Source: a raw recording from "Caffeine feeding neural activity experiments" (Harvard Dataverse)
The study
Five starved, tethered female Drosophila were imaged in 4-min trials before, during and after drinking sucrose alone (one fly) or with low (one) or high (three) caffeine, to follow neural activity and behaviour around feeding. Trials of one fly are repeated measures.

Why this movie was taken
It is a post-feeding trial of the sucrose-only control, starved 21-23 h, starting 14.9 min after the start of the trial in which it was fed 8 mg/ml sucrose. The fly is on an air-supported ball. All neurons express GCaMP6f (calcium) and tdTomato (anatomy). Top left: two-photon cross-section of the cervical connective, dorsal up (inferred), GCaMP green, tdTomato magenta, not motion-corrected; axons appear as ellipses, paired giant fibres at the dorsal midline. Top right: GCaMP dF/F from a motion-corrected stack (black 0 or less, blue 40%, red 100%, orange 200%, yellow 300%, white 400% or more); F0 is this trial's dim frames, background masked, residual motion can mimic signal, mainly at edges. Bottom: synchronised side camera, head right; steps not resolved. 243 frames, 0.986 s each, 0-239.5 s, each averaging 16 scans. 0.48 µm/px across, about 0.5 vertically (inferred); side-view scale unknown.

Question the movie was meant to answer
How, if at all, do calcium signals across the connective vary over the trial, where, and how do they relate to the fly's visible behaviour?

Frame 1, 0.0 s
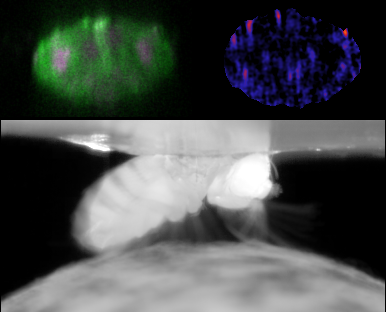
The cervical connective is the fly's neck cable: descending axons carry brain commands to the motor circuits of the ventral nerve cord, and ascending axons return information about limb movement, posture and internal state. Spikes open voltage-gated calcium channels in active axons, and GCaMP6f reports the calcium that enters, more slowly than the spikes themselves; tdTomato marks the axons regardless of activity. With all neurons labelled, descending and ascending traffic cannot be separated by label. This trial asks how that traffic varies after a starved fly has drunk sucrose, and whether it follows movement or also changes without it, as a shift in internal state might produce.

The fly is probably moving its legs now, since they smear into fans beneath the thorax and ahead of the head within the one-second average, though walking cannot be told from other leg movement. Despite this, population calcium is low: most of the connective lies at or below about 40% dF/F, with only narrow foci near 100% or somewhat above. Several lie along the dorsal and lateral margins, where residual motion could mimic activity; the smaller internal ones may be active axons. Two lateral tdTomato-rich patches probably mark fibre groups with relatively little GCaMP signal. One frame cannot show whether calcium follows behaviour.

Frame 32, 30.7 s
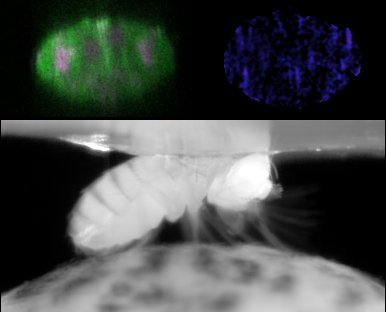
The connective passes through a long active spell, falls near baseline as the fly stands, and stays low when the legs move again. Legs and ball blur for most of the first 20 s, and dorsolateral axons on one side climb to about 300-400% dF/F, a dorsal group near the midline to about 200%, and central foci locally to near 100%. Calcium probably builds up in particular axons during sustained effort, perhaps walking or pushing. The inner dorsolateral GCaMP signal more than triples while tdTomato there hardly changes, so motion cannot explain it; the outer focus, at the margin, is less certain.

The fly stops for one frame at 12.9 s: the ventrolateral and central groups drop at once, but the dorsolateral foci stay at about 150-300%, through slow calcium clearance or continued firing. From about 16 to 20 s the abdomen bends down and the hind legs sweep behind it, perhaps grooming or pushing, while much the same axons remain active. After another pause at 20.8 s the forelegs sweep again.

By 25.7 s the fly stands and the connective is nearly silent, staying so as the proboscis appears from 26.7 to 29.7 s, apart from one dorsolateral spot on the other side. Now the legs blur again, the ball less so, yet calcium stays mostly below 40%. Leg motion alone therefore does not set the signal; vigour, type of movement or time since onset may matter.

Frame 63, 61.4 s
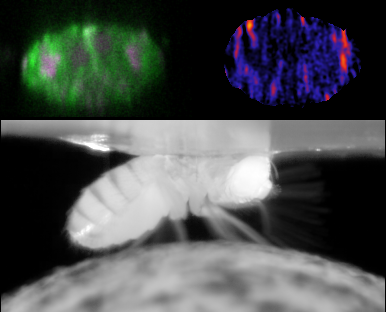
The connective runs through two more active bouts, and much the same axon groups switch on with each. From 31.7 to 37.6 s, with legs and ball blurred in probable walking, the dorsolateral foci return at about 200-400% dF/F and a dorsal focus near the midline at 100-200%. The low signal at 30.7 s was therefore the first second of this bout. At 38.6-39.6 s the fly stops with its proboscis out; most of the connective falls near baseline while the outer dorsolateral axons fade last. Walking and calcium then resume from 40.6 to 46.5 s. A central cluster is strongest around 35 s and nearly absent at 40.6 s, when the ball spins fastest, so not all axons follow effort alike.

When the fly stops at 47.5 s, the dorsal end of the GCaMP-bright midline strand rises to about 80-90% as the other groups fade, perhaps activity around stopping. The connective is near baseline by 49.5 s and stays so through gentle foreleg sweeping. One small dorsolateral spot on the other side persists near 50%, perhaps an axon active at rest.

Movement resumes at 58.4 s, but calcium is still low. At 59.4-60.4 s the forelegs sweep ahead of the face with the hind legs planted, and only a few foci approach 100%. By 61.4 s, with the ball blurred, lateral and ventral foci appear, but the connective has shifted about 7 µm, so this pattern may partly reflect motion.

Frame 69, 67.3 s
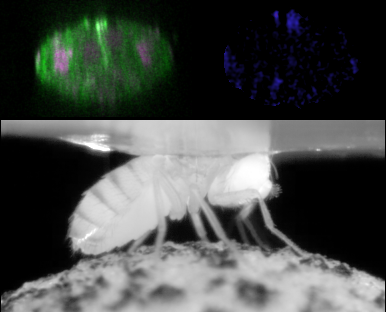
The connective stays engaged while the forelegs work, then quiets within about 2 s of the fly standing. From 61.4 to 65.3 s the forelegs sweep fans ahead of the face, probably reaching or grooming rather than only walking, because at 63.3 s the ball is nearly still.

Two patterns separate. The dorsolateral and lateral foci (about 100-200% dF/F) weaken at 62.3-63.3 s as the ball slows and return at 64.3 s as it turns again. However, the connective also returns to much the same displaced position as at 61.4 s, so motion could recreate part of this pattern. A ventral group instead remains near 80-90% through 65.3 s, paired across the midline in its stronger frames, although the connective moves back by several micrometres. That makes it more credible as axon activity, perhaps tied to the forelegs: in recordings limited to descending axons, two ventral pairs encode head grooming, whereas walking axons lie dorsally (PMC9605690).

By 66.3 s the fly stands, and most foci have faded. The dorsal end of the midline strand briefly approaches 80%, then falls below about 40% by 67.3 s; it rose in the same way at the 47.5 s stop, so it may mark activity around stopping, although it lies near the dorsal edge.

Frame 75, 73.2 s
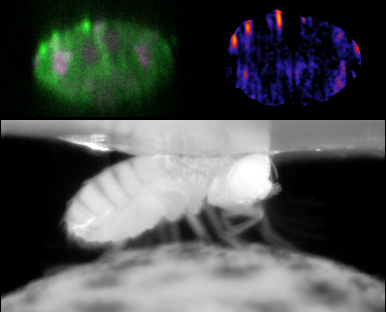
The connective stays quiet while the fly stands, then re-engages over about 2 s as a new bout starts. The proboscis emerges below the head from 68.3 to 70.3 s and the forelegs move faintly, yet most axons stay below 40% dF/F. At 71.3 s the forelegs sweep ahead of the face and the ball spins, yet calcium rises only weakly. By 72.2 s dorsal and dorsolateral foci reach about 200%, and paired ventrolateral ones about 100%. This supports reading the low signal at 30.7 s as early in a bout: calcium probably accumulates in GCaMP-filled axons over repeated spikes.

By 73.2 s the ventrolateral axons dim, while the dorsal focus stays strong, through continued firing or slow clearance. It is also bright in raw GCaMP, and the connective moves little between these frames, which favours activity over motion. Dorsolateral signal is stronger on one side, perhaps from turning or uneven imaging. A midline strand, GCaMP-bright during standing, dims with movement; it may be rest-active axons or a slight tissue shift.

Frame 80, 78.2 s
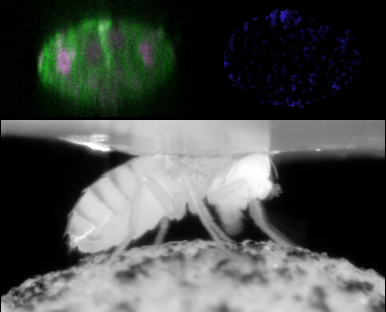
The connective completes another bout, then returns to baseline as the fly stops walking and probably extends its proboscis. At 74.2-75.2 s the legs and ball blur again, probably walking. Dorsolateral axons reach about 200-300% dF/F on the stronger side, and ventrolateral groups rise to about 100% on both sides. The dorsal focus near the midline has already weakened, so these axon groups do not share one time course.

At 76.2 s the ball and rear legs are still but the forelegs keep sweeping, while calcium falls; this foreleg movement alone does not sustain the signal. The sweep is lower than the high one before the face at 59-65 s, so it does not rule out a link between ventral axons and that movement. The dorsolateral foci fade last, over about 2-3 s, consistent with slow calcium clearance or tapering firing.

By 78.2 s a blurred lobe below the head is probably the moving proboscis, yet the connective stays below about 40%. Proboscis motor neurons lie in the brain, so extension need not strongly recruit neck axons, although some ascending neurons do track repeated extensions (PMC10076225). The midline strand is GCaMP-bright again, but its weak dF/F leaves rest activity uncertain.

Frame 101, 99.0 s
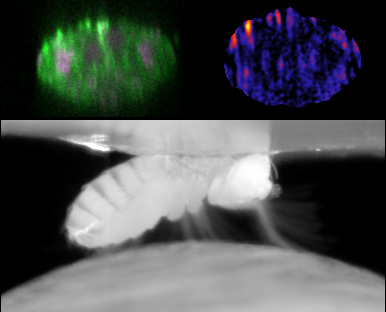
The connective again follows the fly's changes between rest and whole-body effort, and by 99.0 s its recruitment is both strong and widespread. A short bout begins at about 81 s, and by 83.1 s the inner dorsolateral focus on the stronger side exceeds 300% dF/F; by 85.1 s the fly stands and it has faded. A weaker bout at 86.1-87.1 s brings it to only about 100%.

From about 89 to 92 s the proboscis is probably extended again over a still ball. Most axons stay quiet, but a dorsolateral spot on the usually weaker side reaches about 160% at 89.1 s, also visible in raw GCaMP, and about 180% at 94.0 s. It was absent during the similar extension at 78.2 s but faintly present during earlier standing, so it may be a rest-active axon rather than a proboscis signal, though its marginal position leaves motion possible. At 90.1 s a pair of dorsal foci near the midline also flashes to about 100-150% and fades within a second. The fly has not moved off, so these may be axons linked to stopping, posture or proboscis movement.

At 95.0 s the forelegs sweep high before the face with little calcium rise; the connective has shifted, making the lateral foci doubtful. At 99.0 s, as the ball spins fast, dorsolateral axons approach 300% on the stronger side, and much of the interior rises weakly, suggesting broader recruitment during probable walking.

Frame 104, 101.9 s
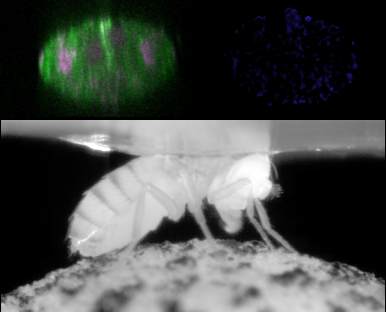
The connective shuts down over about 3 s as the fly goes from whole-body effort to standing with its proboscis out. By 100.0 s the ball and rear legs are still, and the weak interior rise has largely gone. The strongest dorsolateral focus drops from near 300% to about 100% dF/F, although the forelegs still sweep. This again ties calcium more closely to whole-body effort than to this foreleg movement.

The proboscis emerges as the forelegs settle and is clearly extended at 100.9 and 101.9 s, yet the connective approaches silence. The spot on the weaker dorsolateral side is also absent, which argues further against a proboscis signal there.

The dorsal end of the midline strand outlasts most other groups, staying near 60% at 99.0-100.0 s before fading to near baseline. It rose in much the same way at the stops at 47.5 and 66.3 s, so these axons may be active around stopping, although slow clearance is also possible. The strand is GCaMP-bright during movement and at rest here, so it does not reliably dim with movement, and steady firing could be hidden by its high F0.

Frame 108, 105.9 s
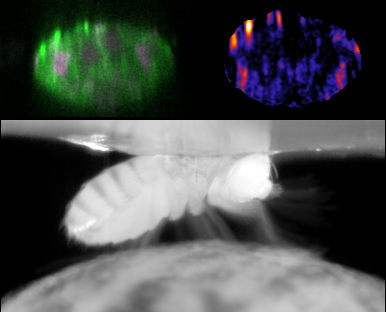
The connective stays nearly silent through about 2 s more of standing, then is recruited quickly as the whole body starts moving. At 102.9-103.9 s the proboscis changes extension, and a faint foreleg sweep appears at 103.9 s, yet almost all axons stay below 40% dF/F. This again suggests that neither movement strongly engages these neck axons.

At 104.9 s the legs and ball blur, probably walking, and a dorsolateral focus on the stronger side leads at about 200%. One second later it reaches about 300-400%, a lateral neighbour about 200%, and the paired ventrolateral and near-midline dorsal groups about 100-150%, with a weak interior rise. The dorsolateral axons may fire earlier or harder, or simply cross the visible threshold first. Their matching raw GCaMP spots favour activity, although the connective has shifted.

The midline strand dims with this onset, so dimming does recur in some bouts, through lower firing or displacement.

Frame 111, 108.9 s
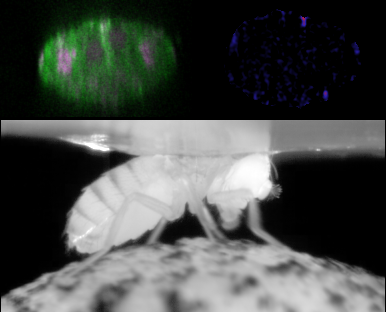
The connective shuts down again as the fly goes from probable walking to standing with its proboscis out, but its axon groups leave the active state at different times. At 106.9 s the legs and ball still blur, yet the strongest dorsolateral focus has already fallen from about 300-400% to about 120% dF/F, and the ventrolateral groups weaken, while its outer neighbour stays near 200%. Meanwhile the lateral focus on the opposite side rises from about 120% to 160%. Command or sensory traffic is probably being redistributed within the bout, perhaps through a turn or slowing, although edge motion remains possible.

By 107.9 s the fly stands and the proboscis emerges; the lateral and dorsolateral foci remain near 100-170%, then drop below 40% by 108.9 s. This roughly one-second tail suits calcium clearance after firing stops. As the proboscis extends further, a small ventral spot appears, with a faint raw GCaMP match. It may be a rest-active axon, but one frame cannot link it to extension. A dorsal spot near the midline also persists, possibly an edge effect.

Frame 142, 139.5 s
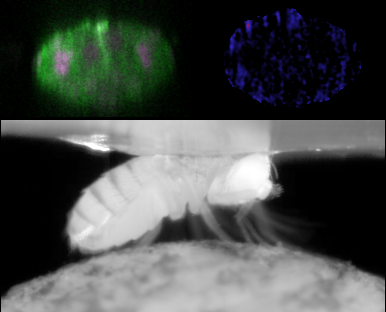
The connective alternates between whole-body bouts and standing, and for about 3 s it shows a different pattern: a pair of ventral axon groups lights up while the forelegs work over an almost still ball. The fly stands, proboscis often out, over a quiet connective until about 113 s. A bout from 113.8 to 116.8 s, probably walking, raises the inner dorsolateral focus to about 400% dF/F and both ventrolateral groups to near 100%. By 118.8 s the fly stands again with its proboscis out, and the connective is nearly silent to 123.7 s.

After a brief movement at 124.7-125.7 s, the forelegs sweep wide fans ahead of the face from 126.7 to 128.7 s with the other legs planted, and the proboscis is fully extended at first. Paired ventral foci rise from about 80-90% to about 130-180%, with raw GCaMP matches on both sides, while the ventrolateral groups stay low. They keep nearly the same place while the connective shifts by about 2 µm, which favours activity. They lie close to the ventral foci seen at 61-65 s, so the ventral-foreleg link looks stronger; descending axons that encode head grooming also form ventral pairs (PMC9605690). Dorsolateral foci are also at about 200-300%. By 129.6 s the forelegs have mostly come down and the ventral pair is fading, while one dorsolateral and one near-midline dorsal focus remain near 100%.

The fly then stands with its proboscis out over a silent connective. A short bout at 135.6 s lifts the dorsal foci to only about 100%, and movement to 139.5 s brings little, perhaps because it is gentler.

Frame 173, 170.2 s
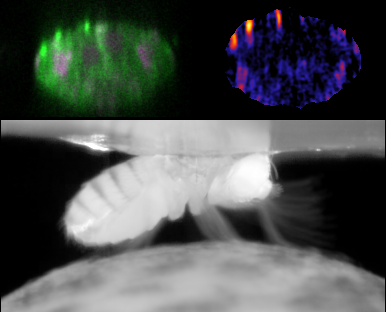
Two whole-body bouts recruit much the same axons, while one dorsolateral group can be strongly active when the ball is nearly still. The connective is almost silent at 144.5 s as the fly largely stands. At 149.4 s the forelegs sweep before the face and the inner dorsolateral focus alone jumps to about 300% dF/F, staying near 250% to 151.4 s. It appears before the connective shifts, with a raw GCaMP match, so it is probably activity tied to the forelegs or posture; the lateral foci at 151.4 s, when the connective has shifted about 5 µm, are doubtful.

A short bout at 152.4-153.4 s blurs legs and ball. The near-midline dorsal focus climbs through it to about 250% and is still there at 154.4 s as the ball slows, while the dorsolateral axons reach about 200%. This is thus the end of a bout, not activity at rest, and by 156.4 s the connective is silent.

At 160.3 and 170.2 s, with legs and ball blurred in probable walking, the strongest dorsolateral axons reach about 300-400% and ventrolateral groups rise to about 100% on both sides. Between them the fly stops at 163.3-164.3 s with the forelegs still sweeping. The dorsolateral signal falls by nearly half in the first second, yet one ventrolateral group barely falls, so the ventrolateral axons do not always switch off with the ball. They may carry walking commands or leg feedback. When the ball turns again at 165.3 s, calcium stays low at first. The raised abdomen at 170.2 s suggests a posture change too.

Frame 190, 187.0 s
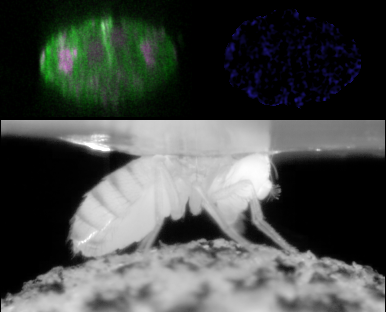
The connective switches between full recruitment and near silence as whole-body bouts start and stop. Activity carries through 173.2 s and is nearly gone by 175.2 s, as the fly stands and the proboscis emerges. The legs and ball begin to blur again at 176.2 s while calcium is still low, another first-second lag, and recruitment is strong at 178.1 and 184.1 s, probably during walking. The strongest dorsolateral axons again reach about 400% dF/F, so these recruitments show no clear run-down.

The other axon groups vary: a central cluster nears 100% at 178.1 s but is weaker at 184.1 s. The top of the midline strand reaches about 100% at 173.2 s and keeps most of that at 174.2 s, when the fly has stopped and the dorsolateral foci have more than halved. Its rise therefore straddles the stop, as at 47.5, 66.3 and 100.0 s, which suits axons active around stopping. Some descending axons that encode rest lie close to the giant fibres in other recordings (PMC9605690), but this strand is not identified. The paired dark profiles beside the dorsal midline, probably the giant fibres, stay quiet; elsewhere these neurons drive escape.

By 181.1 s, with the proboscis probably out, and at 187.0 s as the fly stands, the connective is below 40%. Resting signal thus returns to this trial's own baseline; because F0 comes from the same trial, this cannot show whether sucrose changed that baseline.

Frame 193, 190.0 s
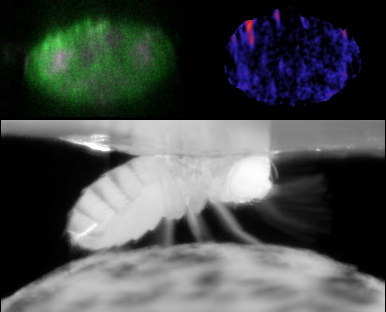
The connective is recruited again within about 2 s as the fly goes from standing, probably with its proboscis partly out, to whole-body movement. At 188.0 s the stance is overlaid by the first leg blur, and a dorsolateral focus on the stronger side is already at about 60% dF/F. By 189.0 s the legs and ball are fully blurred, probably walking, and the lobe below the head has gone. Dorsolateral and near-midline dorsal axons now reach about 100-150%, and both flanks rise weakly. These dorsolateral axons again lead, or cross the visible threshold first.

At 190.0 s the ball slows and the rear legs blur less, while the forelegs sweep ahead of the face. The near-midline and outermost dorsolateral foci weaken, but an inner dorsolateral one extends deeper, so the mix of active axons may be changing with the movement. The connective has also shifted and blurred, so displacement could explain some of this, including the dimmed midline strand.

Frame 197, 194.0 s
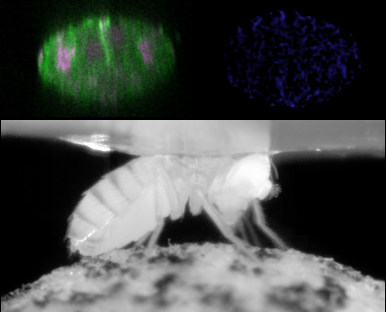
The connective shuts down in stages as the fly goes from whole-body effort to standing with its proboscis out, again closely following the movement. As the ball slows at 191.0 s and is nearly still at 192.0 s, the forelegs still sweep, but the dorsolateral focus shrinks and the flanks dim. Meanwhile a lateral focus on the opposite side reaches about 70% dF/F. It lies several micrometres inside the margin where the 106.9 s lateral focus sat, and the same place lit at 61.4, 95.0 and 151.4 s, each time with the forelegs raised and the connective pulled several micrometres aside. It is therefore probably displacement, though axons tied to that posture remain possible. By 193.0 s the forelegs come down and the proboscis emerges, leaving mainly a brief dorsal focus near the midline. At 194.0 s the proboscis is out and every axon group is below 40%, so holding it extended needs little visible neck traffic.

The midline strand and the tdTomato-rich patches fade and sharpen together here. Because tdTomato does not report calcium, displacement explains the strand's dimming during movement better than reduced firing does.

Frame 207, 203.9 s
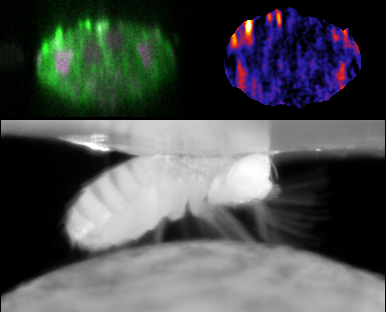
The connective barely responds to a first, partial movement, then is strongly recruited within about 2 s by a vigorous one. From 196.9 to 198.9 s the forelegs sweep and the ball turns on and off, with the proboscis out again by 198.9 s, yet the interior rises only faintly, below 40% dF/F. Low vigour or a different leg pattern, perhaps a gentle push, is likely, though the ball spins clearly only at 198.9 s, too briefly for much calcium to build.

At 199.9 s, with the ball nearly still, paired dorsal foci near the midline reach about 70-120%; the stronger remains near 95% at 200.9 s and has halved by 201.9 s. A pair at the same place flashed at 90.1 s, also over a still ball with the proboscis out. These may be stopping-, posture- or proboscis-related axons, although they lie at the edge.

Walking probably begins at 202.9 s, when the inner dorsolateral focus is already above 300%. By 203.9 s the legs and ball blur fully, the proboscis is in and the abdomen is slightly raised. Dorsolateral axons reach about 400% on the stronger side, with matching raw GCaMP spots, and ventrolateral groups about 100% on both sides, so this whole-body recruitment remains undiminished.

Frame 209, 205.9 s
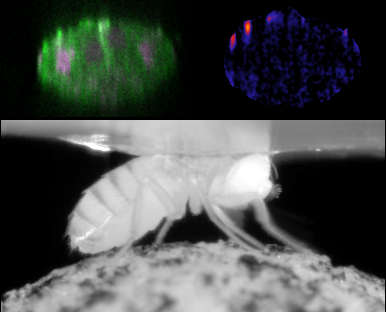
The connective disengages as the fly goes from whole-body effort to standing, its axon groups fading at somewhat different rates. By 204.9 s the ball is still, the rear legs are planted and only a faint foreleg sweep remains. The ventrolateral groups have fallen to about half of their level at 203.9 s, and by 205.9 s to about a seventh. The strongest dorsolateral axons fall a little more slowly, keeping about 60% of their mean signal at 204.9 s and 30% at 205.9 s; their peak steps from the 400% dF/F ceiling to about 350% and then 190%, when most of the connective is below 40%.

Much of the difference that the eye sees thus comes from the higher starting level, which takes longer to fade. Slow calcium clearance in heavily loaded axons is probably the main cause, with some continued firing possible, perhaps for posture or the last foreleg movement. Matching raw GCaMP spots support a real signal, although the outer one lies at the edge. A faint blurred lobe below the head at 205.9 s is probably the proboscis re-emerging, without new recruitment in the connective.

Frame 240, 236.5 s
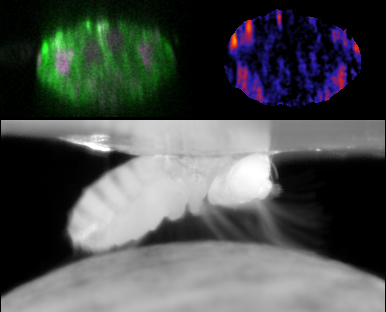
The connective goes through four more whole-body bouts, and late in the trial its recruitment is still strong and widespread. A short bout at 206.8-208.8 s raises dorsolateral and near-midline dorsal axons to about 150-200% dF/F. At 210.8 s the forelegs sweep over a still ball with the rear legs planted, and little beyond one dorsolateral focus exceeds 100%. When legs and ball blur at 214.8-220.7, 224.7-228.6 and from 232.6 s, probably walking, dorsolateral and near-midline dorsal axons return. Dorsolateral signal is highest at 215.7-216.7 s, up to about 400% and strong on both sides, and the paired ventrolateral groups reach near 100% at 216.7 s and again from 233.6 to 236.5 s. The mix still varies within bouts, perhaps with speed, turning or leg loading.

The marginal lateral focus opposite the stronger side reaches about 110-140% during fast movement at 226.6 and 236.5 s, with matching raw GCaMP, so it is not specific to stopping.

In the first still second at 221.7 s, with the proboscis out, the dorsolateral axons are still near 100%, and they are almost gone one second later. At 231.6 s the standing fly keeps only a faint marginal spot. Resting dF/F has not risen visibly, though this trial alone cannot isolate an effect of sucrose.

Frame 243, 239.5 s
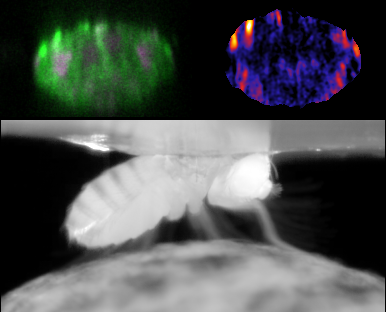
The connective stays recruited for the last 3 s of the trial, and its inner dorsolateral axons peak in the final frame. At 237.5 s the ball's pattern becomes slightly more visible while the legs keep blurring, probably in somewhat slower walking. The inner dorsolateral focus on the stronger side stays near 160-190% dF/F to 238.5 s, then jumps to about 400% at 239.5 s. The connective sits in much the same place at 237.5 and 239.5 s, and the raw GCaMP spots brighten too, which favours activity. A one-second jump suits a fresh burst of firing better than slow accumulation, but with no later frame its link to speed, effort or posture stays open; the abdomen is also slightly raised.

The ventrolateral groups stay near 100%, peaking at 238.5 s and narrowing by 239.5 s, while the ventral interior rises weakly. The near-midline dorsal focus dips, then peaks at 238.5 s when the connective shifts, so motion may contribute there.

The trial thus ends mid-bout. Throughout it, calcium has mainly followed bouts of whole-body movement, in axon groups with differing time courses, over a resting baseline without visible drift.

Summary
The cervical connective carries descending commands and ascending body-state signals between brain and ventral nerve cord. Spikes admit calcium into its axons, which GCaMP6f reports with a lag. Over four minutes the fly alternated between whole-body bouts, probably walking, and standing, often with its proboscis out. Most bouts recruited similar groups within about 2 s: dorsolateral axons reached about 300-400% dF/F in the strongest (105.9, 203.9, 239.5 s), while paired ventrolateral groups reached about 100%. A lateral group and a dorsal group near the midline varied more.

When the fly stopped, most groups faded over roughly 1-3 s. The outer dorsolateral axons usually faded more slowly than the ventrolateral ones, but the inner ones did not consistently. Standing left the connective nearly silent (78.2, 181.1, 194.0 s), apart from occasional foci. Foreleg sweeping over a still ball did not sustain broad recruitment (76.2, 192.0 s), but at 126.7-128.7 s it came with a distinct pair of ventral foci at up to about 130-180%. Recruitment remained strong to the end, which came mid-bout.

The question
The movie answers this largely for movement, not for sucrose. Calcium varied mainly with whole-body movement: mean dF/F across the connective was about three times higher when the ball spun than when it was still (19% against 6%), concentrated dorsolaterally and ventrolaterally. Mismatches were mostly first seconds of a movement (30.7, 71.3, 176.2 s), when calcium had not yet built up, or last seconds after it. Proboscis extension brought no consistent recruitment. Another trial of this fly, 41 min after feeding began, showed a similar movement pattern.

The connective shifts during movement, so marginal signals are less certain, although at the inner dorsolateral focus GCaMP rose over threefold while tdTomato hardly changed. Resting dF/F showed no drift, but F0 comes from this trial's dim frames, so a steady effect of sucrose would be hidden.

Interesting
First, the ventral pair lights when the forelegs sweep before the face (126.7-128.7 s, more weakly at 61-65 s), without the ventrolateral groups at 126.7-128.7 s. Descending axons encoding head grooming also form ventral pairs, whereas walking axons lie dorsally (PMC9605690), so grooming commands are a good candidate. My confidence is moderate: the behaviour could be reaching, several other foreleg sweeps lack the pair, and ascending axons are labelled too. Brain-only GCaMP with leg tracking could test this.

Second, the proboscis repeatedly emerges as walking stops, with the connective quiet (78.2, 100.9, 194.0 s). Walking and extension may compete, or a recently fed fly may pause to search for food. The sequence is fairly clear; its cause is a guess. Scoring extensions before and after feeding, and silencing walking neurons, would help.

Third, dorsal axons near the midline act around stops: a pair flashes over a still ball (90.1, 199.9-200.9 s), and the midline strand rises as the fly halts (47.5, 66.3, 174.2 s). They may signal stopping or posture; rest-encoding descending axons lie near the giant fibres elsewhere (PMC9605690). My confidence is low because they lie near the edge. Stop-triggered averages of tdTomato-corrected GCaMP, checked in calcium-insensitive GFP controls, could separate activity from motion.

